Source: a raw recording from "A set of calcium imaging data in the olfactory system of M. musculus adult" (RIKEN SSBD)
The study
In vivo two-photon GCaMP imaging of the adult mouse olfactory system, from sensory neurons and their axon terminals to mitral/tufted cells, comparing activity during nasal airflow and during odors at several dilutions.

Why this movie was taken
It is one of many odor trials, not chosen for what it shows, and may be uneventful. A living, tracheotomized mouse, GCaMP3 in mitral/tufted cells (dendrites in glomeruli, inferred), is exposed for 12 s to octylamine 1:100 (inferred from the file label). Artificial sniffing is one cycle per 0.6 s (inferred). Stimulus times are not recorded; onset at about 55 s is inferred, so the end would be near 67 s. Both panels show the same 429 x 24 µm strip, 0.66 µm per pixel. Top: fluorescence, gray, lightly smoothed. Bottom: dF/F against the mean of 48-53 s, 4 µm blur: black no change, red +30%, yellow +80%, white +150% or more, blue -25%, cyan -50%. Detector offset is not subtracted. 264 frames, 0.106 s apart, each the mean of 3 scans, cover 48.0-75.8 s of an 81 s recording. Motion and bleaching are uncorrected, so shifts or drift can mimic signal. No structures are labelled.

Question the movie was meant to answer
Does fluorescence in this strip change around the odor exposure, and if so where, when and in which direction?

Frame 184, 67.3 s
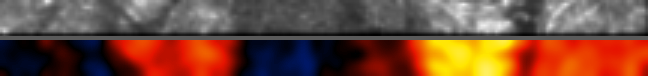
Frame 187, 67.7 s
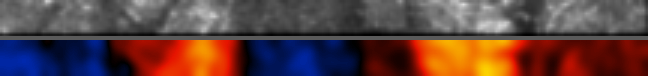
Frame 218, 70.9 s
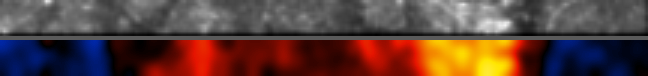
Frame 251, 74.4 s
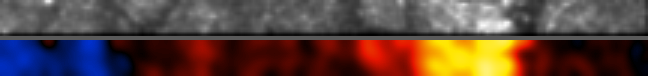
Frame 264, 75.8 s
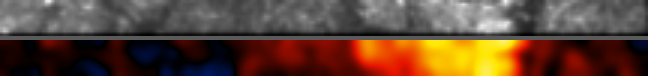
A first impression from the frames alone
A patch nearly silent during the odor is recruited gradually afterwards, with its focus on the far side from the active neighbour. Frames: the patch stays near baseline through the odor, is modestly raised by 68.6 s, and reaches 25-40% by 74-75.8 s. Its focus is about 55% at the last frame. From 70.9 s, and clearly at 74.1-75.8 s, the brightest part lies against the border away from the persistent glomerulus, with weaker signal between them. Inference: this profile argues against glow or simple spread of excitation through the shared border, as does the lack of signal when the neighbour was already at 70% during the odor. The patch may have its own slow input, be released from odor-period inhibition, or be a separate compartment joined to the persistent state by tufted or short-axon cells. The notes report recurrence in three repeats.

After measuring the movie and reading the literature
Neighbouring patch switches on after the odor stops
In four of four trials of one odor at one imaging site, a 30-micrometre patch of the mouse smell-processing bulb stays nearly quiet during a 12-second odor, then brightens over the following 4-8 seconds, most strongly on the side away from an active neighbour; the cause is untested.

What was not tested comes first. These files hold one odor, dose and duration, at one site in presumably one mouse. Whether the late signal is a true OFF response, what drives it, and how the patch connects to its neighbour cannot be decided from them.

What is seen is solid. A patch of mitral/tufted dendrites about 30 um wide stays near baseline during octylamine and brightens afterwards in four of four trials. Its far edge goes from 2-8% during the odor to 65-77% at 74-76 s; the side near the persistent glomerulus ends at 41-54%. The far edge exceeds the near side in four of four, with intervals above zero, in absolute fluorescence and in both halves of the strip. Lateral shifts are far too small to explain it. The patch is not perfectly silent: three of four trials have a small onset transient, and weak sniff modulation is present.

Glow from the neighbour is not the main cause. The patch follows the neighbour with slope 0.05-0.17 in the odor but 1.3-2.0 afterwards, in four of four, and late relative change dips between them. This supports a distinct compartment.

The reader's stronger claim, that the far-side focus argues against spread through the border, is only partly supported. The near side reaches half-rise 0.2-0.6 s before the focus in three of four trials. The neighbour also rises again after the odor, at nearly the same half-time as the focus in all four, though in one trial this depends on smoothing. Their slow traces correlate 0.93-0.99, 0.55-0.79 after removing a quadratic trend, and inconsistently after a cubic one. A shared drive, or recruitment by the neighbour once inhibition lifts, both remain possible. I had read the coherence of fast fluctuations inside the patch as proof of one unit; equally spaced regions elsewhere are as coherent, so that argument is dropped.

After the odor the neighbour's sniff modulation falls from 14-19% to 1-10% in four of four, so its activity is mainly tonic. Network after-activity would do this, and so would retained amine.

Averaging three scans and light smoothing cannot create a regional rise lasting seconds, but the excerpt ends before any decay is seen, and one thin plane cannot show the patch's whole outline.

Nearest opened paper: PMC4219419 reports slow and occasional off-responses in mitral cells; PMC3578271 proves OFF responses in juxtaglomerular cells by varying odor duration. What remains new is the spatial arrangement. The source paper and the odor-afterimage paper could not be read, so I call it a reproducible new case of a known kind.

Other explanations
1. Lingering octylamine giving tonic or low-dose sensory input: open, about 35%. It could drive both the patch and the neighbour's re-rise. No test possible here.
2. Spread from the neighbour, synaptic or through the shared border: not excluded, about 15%. FOR: near side leads the focus by 0.2-0.6 s in 3 of 4, and the neighbour re-rises at the same time. AGAINST: strongest at the far edge 4 of 4, weaker gap, and no recruitment while the neighbour was at about 0.7-0.9 in the odor, unless inhibition blocked it then.
3. Out-of-focus light: about 3% as main cause. Odor-period bleed is 1-10% of neighbour dF in the patch versus 27-97% late.
4. Out-of-plane part of the neighbour's tuft or sister cells with a different time course: about 10%, no z-stack.
5. Motion, z-drift or processing: about 2%. z-drift cannot be measured directly; same timing in 4 of 4 while other regions fall or stay flat.
6. Spontaneous event: about 2%. After odor in 4 of 4, none in 4 pre-odor windows.
7. Slow delayed ON response rather than OFF: untested; one odor duration only.

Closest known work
Nearest opened: PMC4219419 (passages). Same: delayed, slowly rising and occasional off-responses in mitral cells during and after long odors. Differs: single cells; no off-responses in almost 1000 external-tufted cell-odor pairs; no patch beside a persistent glomerulus in the passages read. Left as new: only the spatial case, a narrow M/T region next to a persistent glomerulus recruited after the odor with a far-side focus.
PMC3578271 (passages): OFF responses in juxtaglomerular cells, proven by varying odor duration, the test missing here. Differs: interneurons, transient.
PMC8059884 (passages): glutamate signals onto M/T dendrites can rise slowly or outlast odor, differing among glomeruli; favours the input rival.
PMC3610170 (passages): apparent offset responses in M/T glomeruli can follow sniff bursts; less likely here because sniffing is artificial (inferred).
PMC7073388 (passages): amine responses of TAAR glomeruli with GCaMP3; no post-odor recruitment in passages read.
PMC11908152 (passages): M/T glomeruli with weaker responses at higher dose, attributed to inhibition.
PMC5890244 (passages): diverse sister M/T responses to one receptor's ligands; makes rival 4 possible. PMC5719977 opened, search words not found.
Not openable: PMC3761593 (Patterson 2013, odor afterimage). Matsumoto 2009 (persistent mitral discharge): title only. Either could contain this.

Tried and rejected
Fixed-ratio bleed (rejected). Lateral motion (too small). Ratio inflation at a dim border (rejected: absolute dF also peaks there, 4 of 4). Saturation, repeated frames.
Projection, averaging and excerpting: each frame averages 3 scans and the gray is lightly smoothed, which could soften edges or damp sniff modulation but cannot create a seconds-long rise confined to one region. The 4 um blur of the color panel was avoided by using gray. The excerpt ends at 75.8 of 81 s, so the peak and decay are not seen: trials 11 and 14 are still rising, 13 and 15 are at or past a plateau, and peak-based half-times are lower bounds where still rising. A single optical plane 24 um high hides the patch's full outline; a cut through a larger structure could make the focus. Detector offset is not subtracted, so true dF/F may be larger.
Evidence claims withdrawn: within-patch fluctuation correlation (fails its distance control); rank-1 SVD fraction (uncentred). No reproducible slope lag (-0.32, 1.16, 2.11 s in the three displayed). Patch sniff modulation after odor 0.5-8%, uninformative. First registration script failed.

